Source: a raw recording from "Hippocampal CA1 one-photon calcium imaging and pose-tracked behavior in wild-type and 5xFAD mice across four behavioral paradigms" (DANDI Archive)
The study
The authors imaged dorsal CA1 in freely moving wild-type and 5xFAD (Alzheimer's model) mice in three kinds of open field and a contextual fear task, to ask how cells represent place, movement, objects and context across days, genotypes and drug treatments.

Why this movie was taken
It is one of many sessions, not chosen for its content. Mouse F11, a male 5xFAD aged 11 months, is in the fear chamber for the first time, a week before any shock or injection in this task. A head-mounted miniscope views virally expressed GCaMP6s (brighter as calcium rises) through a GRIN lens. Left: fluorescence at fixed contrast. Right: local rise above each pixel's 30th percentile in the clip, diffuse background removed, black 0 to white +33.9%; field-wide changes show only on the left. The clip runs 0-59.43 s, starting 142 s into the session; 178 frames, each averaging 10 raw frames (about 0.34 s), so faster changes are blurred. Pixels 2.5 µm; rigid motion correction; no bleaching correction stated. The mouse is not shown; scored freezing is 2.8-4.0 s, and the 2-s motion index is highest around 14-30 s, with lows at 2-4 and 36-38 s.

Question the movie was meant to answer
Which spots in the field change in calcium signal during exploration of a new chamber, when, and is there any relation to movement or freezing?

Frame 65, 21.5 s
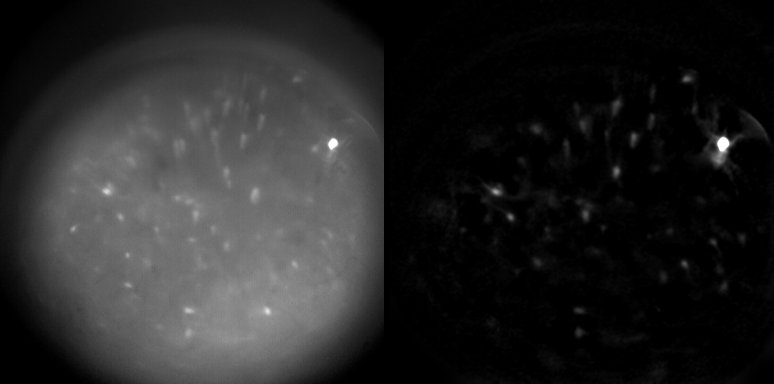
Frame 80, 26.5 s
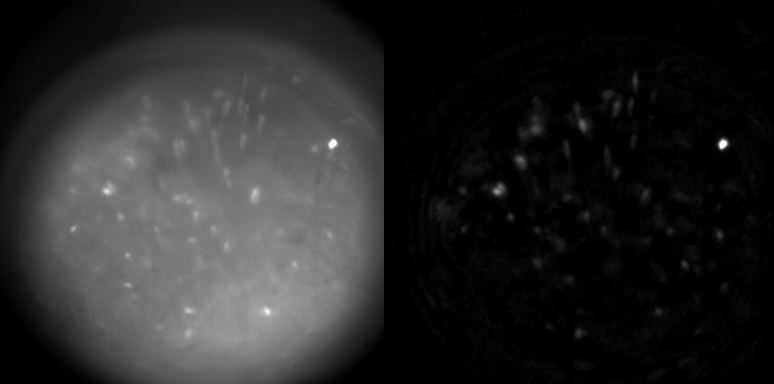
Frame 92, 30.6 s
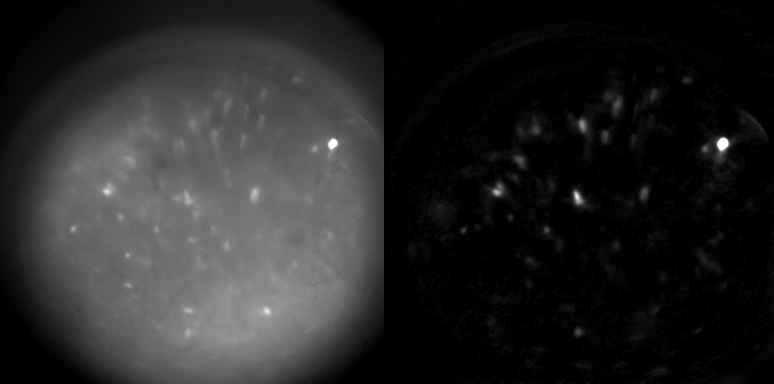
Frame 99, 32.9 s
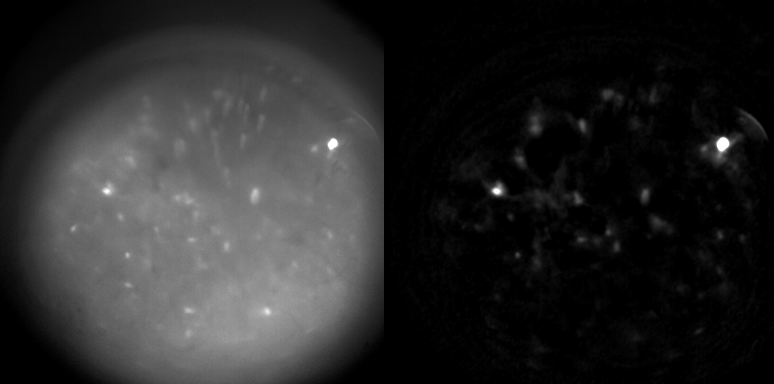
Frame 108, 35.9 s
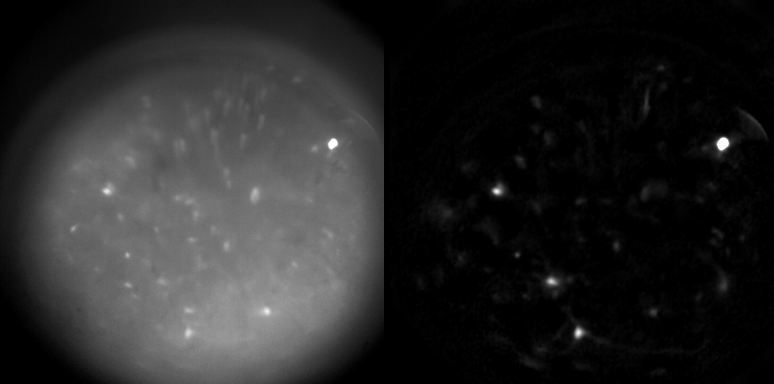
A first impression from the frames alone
One neuron with repeated arbor-filling bursts and a somatic calcium elevation lasting tens of seconds. Seen: the soma reaches the display ceiling near 20.8 s, dips by 28.5 s, and bursts again near 28.9, 31.6 and (weakly) 46.3 s. It stays near or at the ceiling for most of 21-52 s. Its branches flare and fade within a few seconds, and no other cell lights so wide an arbor so often. Known: complex-spike bursts and plateau potentials can fill CA1 dendrites with calcium, and hyperactive neurons have been reported in amyloid models. Inference: the slower rim decay after 31.6 s, compared with after 21 s, could mean residual spiking, plateau-driven plasticity, impaired calcium extrusion or an interneuron. The weak branch flare at 46.3 s against the strong one at 31.6 s suggests that dendritic invasion varies between bursts.

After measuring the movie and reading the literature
Four bursts in one bright neuron, ordinary calcium decay
One very bright hippocampal neuron showed four sudden calcium rises that each lit the same branches roughly in proportion to the cell body, and its apparently non-stop glow is mostly overlapping, fading responses made to look flat by the display's brightness ceiling.

A bright neuron near the right lens margin does burst repeatedly and its branches do light up. The proposed tens-of-seconds elevation and variable dendritic invasion are not supported. First, what could not be tested: spiking, cell type, plaque distance, the whole session at full rate, and arbor frequency in the four crowded movies of other mice.

Four of four rises, at 20.8, 28.9, 31.6 and 46.3 s, carry the same branch map (r 0.60-0.87; near zero at control times). Off-event frames match it at no more than 0.21, against 0.74-0.95 at the bursts.

The soma is clipped, so I measured its unclipped flank. It falls to 20% and 13% of maximum before the second and fourth bursts and exceeds half-maximum for only 18% of the clip. It does not quite regain its base, so a small residual elevation is possible. The display made the plateau: a fixed ceiling flattens the soma, ten-frame averaging hides spikes and fast onsets, and the 59-s excerpt hides the earlier activity from which the cell was fading at time zero. Clipping cannot create the rises, which are present in unclipped pixels and branches.

The weak flare at 46.3 s is a weak somatic event. With templates that exclude the bursts compared, arbor amplitudes relative to burst 1 are 0.63, 0.47 and 0.34 against soma 0.61, 0.49 and 0.36. Earlier masks chosen from burst 1 suggested weaker outer branches, and right-panel branches were low at burst 4. The held-out test removes the outer deficit, though single-branch failures remain untested. Such soma-dendrite scaling is described in CA1 interneurons of awake mice (PMC6428725).

Evidence against an entirely ordinary cell is the slower soma decay after 31.6 s: 7.8 s, against 4.5 s after bursts 1 and 4, and a half-decay beyond this movie's 90th percentile. Yet the median for other cells in this movie is 4.5 s, and 7.7 and 6.2 s in two wild-type movies, possibly lengthened by crowding. The arbor first faded normally (2.4 s) and slowed only later. Small further inputs fit this better than failed extrusion; this is inference.

The rim arc follows the soma (r=0.96) and is probably scattered soma light. By eye, three of six other cells inspected also show branches, less widely. In the same mouse two weeks later, 0 of 178 frames show the arbor, although focus may differ. Motion showed no relation, with only four events.

The record describes no such event and no dataset paper was found. I claim this for one cell only: an ordinary bright bursting neuron whose display exaggerates persistence.

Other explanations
1. Sustained somatic calcium elevation: against, the flank falls to 13-20% of maximum between bursts; for, it never quite reaches base between 21 and 52 s. A small residual elevation remains possible. 0.08. 
2. Impaired extrusion or amyloid hyperactivity: for, slower decay after burst 3. Against, bursts 1 and 4 decay at the movie's median, and two wild-type movies have longer medians (crowding may inflate them). Needs plaque maps, many cells per genotype and whole sessions; not run. 0.05. 
3. Variable dendritic invasion: contradicted in 4 of 4 bursts for the whole arbor. For: upper branches at burst 3 give 0.40 [0.30-0.50] against soma 0.49, a check outer bands and right-panel burst 4 fall below the soma, and in a check the inner 13-18 px band sits slightly above it. Single-branch or sub-0.34-s failures are untested. 0.06. 
4. Arbor as scatter or motion: against, discrete reproducible branches, decay faster than soma and rim, none at control times. 0.03 for the branches; the rim arc is probably scattered soma light (0.9). 
5. Interneuron rather than pyramidal cell (compatible with the main explanation): multipolar in-plane arbor and a non-selective promoter allow it; basal dendrites look similar. About 0.4; not testable here. 
6. Plateau-driven plasticity: no voltage or position; not testable.

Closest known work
Nearest: PMC6428725 (opened), two-photon imaging of CA1 oriens/alveus interneurons in awake mice. Same: somatic calcium events spread through branches to about 100 µm, with dendritic amplitude linearly related to somatic amplitude. Differs: head-fixed, GCaMP6f, identified interneurons, coupling during locomotion. Left as new: only that one unidentified cell shows this in a one-photon recording of a freely moving 5xFAD mouse. 
PMC6974354 (abstract only): coupled soma and tuft calcium in V1 layer 5, GCaMP6s. 
PMC6861217 (passages read): seconds-long plateaus in OLM cells in vitro; no plateau or cell type shown here. 
PMC9723144 (passages read): more hyperactive CA1 cells during running in APP/PS1 mice, a population result with controls. 
PMC12405281 (passages read): one-photon CA1 imaging in 5xFAD during fear conditioning; passages seen give population measures, not arbors.

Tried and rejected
Clipped core trace: flattened by the ceiling. Exponentials with free offset: unstable, negative offsets. Deconvolution: free inputs mean fit error cannot select tau; used only to locate inputs. Scaling in a check used a template containing all four bursts, so it was partly circular; repeated with templates that exclude both bursts being compared. A check distance bands used a mask chosen from burst 1, which inflates burst 1: outer bands gave 0.46 and 0.28 for burst 4 to 0.48 and 0.40 for burst 2, below or near soma; with held-out templates the deficit vanished. Right-panel branch jumps gave burst 4 only 0.26-0.28 of burst 1 against soma 0.40. Arbor index across movies: crowding and diffuse background fill the annulus. Same cell in the later session: a dim spot about 5 px from the predicted place; identity and focus uncertain, so no claim about the cell's fate.

